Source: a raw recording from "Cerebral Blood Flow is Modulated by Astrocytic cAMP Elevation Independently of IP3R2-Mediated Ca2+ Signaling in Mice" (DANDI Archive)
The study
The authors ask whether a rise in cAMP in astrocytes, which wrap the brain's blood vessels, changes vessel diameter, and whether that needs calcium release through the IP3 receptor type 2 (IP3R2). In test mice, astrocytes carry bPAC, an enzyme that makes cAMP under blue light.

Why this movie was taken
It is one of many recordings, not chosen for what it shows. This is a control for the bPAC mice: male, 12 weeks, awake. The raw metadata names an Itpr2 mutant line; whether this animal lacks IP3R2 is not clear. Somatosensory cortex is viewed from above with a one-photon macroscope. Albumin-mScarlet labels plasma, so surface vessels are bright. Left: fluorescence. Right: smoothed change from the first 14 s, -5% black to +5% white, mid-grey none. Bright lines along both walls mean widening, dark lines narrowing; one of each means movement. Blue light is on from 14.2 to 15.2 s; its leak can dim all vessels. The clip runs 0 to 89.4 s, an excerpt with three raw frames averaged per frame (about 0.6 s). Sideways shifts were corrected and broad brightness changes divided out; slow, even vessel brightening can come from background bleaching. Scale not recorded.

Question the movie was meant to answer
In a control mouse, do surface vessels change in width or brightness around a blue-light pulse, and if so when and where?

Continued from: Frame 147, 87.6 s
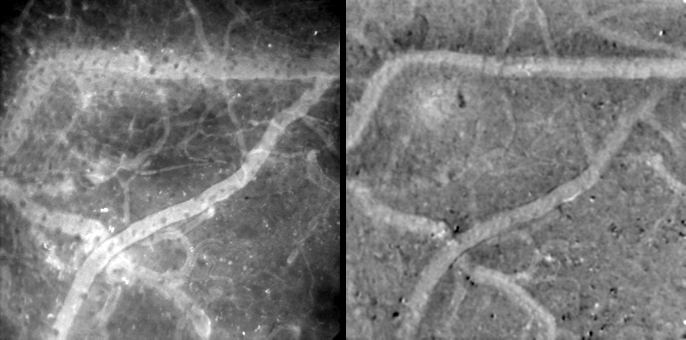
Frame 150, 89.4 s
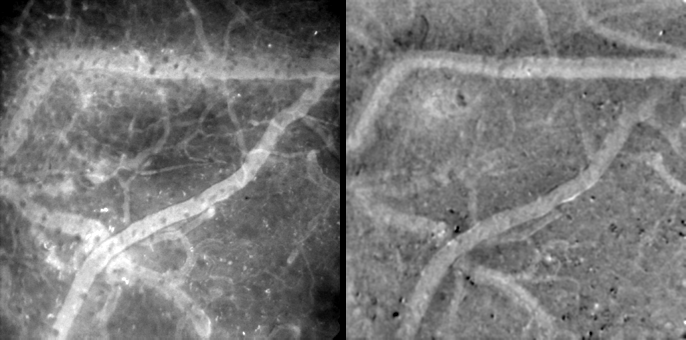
The probable vein ends the clip carrying plasma-rich blood, after one more brief separation of its streams. At 88.2 s a thin dark line, probably red-cell-rich blood, splits off an outer stream before and around the bend, just as a small vessel on the outer side brightens. By 88.8 s the line extends into the straight segment, and by 89.4 s the lumen is bright throughout, again fitting flow away from the bend. The two arms of the lower curved vessel, which probably passes beneath the trunk, dim modestly, probably through shifting blood content.

The forked branch beneath the vein and the small vessel beside the arterial trunk brighten by 88.8-89.4 s, and the trunk is about 1.5% wider than at baseline, so slight arteriolar relaxation is possible. Its only large dilation remains the one around the pulse, about 17% against the 2-4% of the brief later ones. That happened without bPAC, but one trial cannot separate photorelaxation, arousal or coincidence. The vein's swings were present before the light and continue to the end, although around a brighter average than before it.

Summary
Pial arteries control blood delivery to the cortex through smooth-muscle tone, and veins collect the outflow. The probable arterial trunk kept its width within about 1% before the light. It began dilating by 15.0 s with several branches, peaked about 17% wider near 16.2 s and regained most of its tone by 18.6-19.2 s. Its lumen darkened while wide and recovered with its width, perhaps because faster inflow carried more red cells. Brief widenings of 2-4%, shared with a branch, followed without light at 26.4-27.0, 57.0-58.2, 79.2-79.8 and about 82.2 s; vasomotion or arousal would fit. Other late wall lines were one-sided displacement.

The probable vein showed no convincing widening, but its plasma content varied throughout. It dipped before the light (1.8-3.6 s), darkened at 17.4 s, then carried plasma-rich blood in repeated fills and washouts to 89.4 s. From 23.4 s its mean stayed about 1% above the pre-light level. Changes often began before the bend and crossed to the straight segment within about 0.6 s, and tributary streams ran side by side. The trunk and lower curved vessel brightened slowly, probably partly from background bleaching.

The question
Partly answered. The arterial trunk and several branches widened around the pulse: +6% at 15.0 s, +15-17% at 15.6-16.2 s, +9% at 17.4 s and under 3% by 18.6 s. The vein did not, which argues against movement alone. Its dimming during the light was probably leak. Its darkening at 17.4 s might reflect red-cell-rich blood arriving after the dilation, but a similar dip preceded the pulse. Its lasting brightening began seconds after the pulse and may be plasma-richer outflow or a small refocusing. A second recording from this animal dilated at the same time and for a similar duration; of two other controls, one dilated weakly, no more than it did spontaneously, and one did not. That makes coincidence less likely in this animal but not a general rule. Blue light relaxes smooth muscle and dilates surface arterioles, not veins, in mice without opsins (PMC5290324). However, a brief whisker stimulus in awake mice also dilates pial arteries with a peak at 1.3-2 s (PMC7481125), so photorelaxation and arousal both remain open. The uncertain IP3R2 status prevents a conclusion about that receptor.

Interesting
1. The trunk's lumen darkened as it dilated and recovered with its width. Red-cell content may have risen with flow. I am moderately sure of the link and unsure of the cause, since light leak and refocusing could contribute. Labelled red cells and line scans, repeated without light, would test it.

2. The vein carried separate plasma-rich and red-cell-rich streams whose content varied over seconds. This could report changing drainage from different cortical territories. I am fairly sure of streaming, less sure of its sources. Tracking labelled red cells in each tributary would test this.

3. A compact dark spot inside the bend stayed at one site. It was weak before the light, strong from 17.4 to about 29 s, intermittent until 71 s and strong again from 76.2 s. Such recurrence makes a newly lodged cell unlikely; a diving vessel with varying red-cell content or focus is possible. A diffuse patch beside it brightened from about 60 s to roughly 2% by 81 s. I have low confidence in either identity. Two-photon depth imaging with leukocyte and red-cell labels would show what the spot is and whether the patch is plasma within vessels.

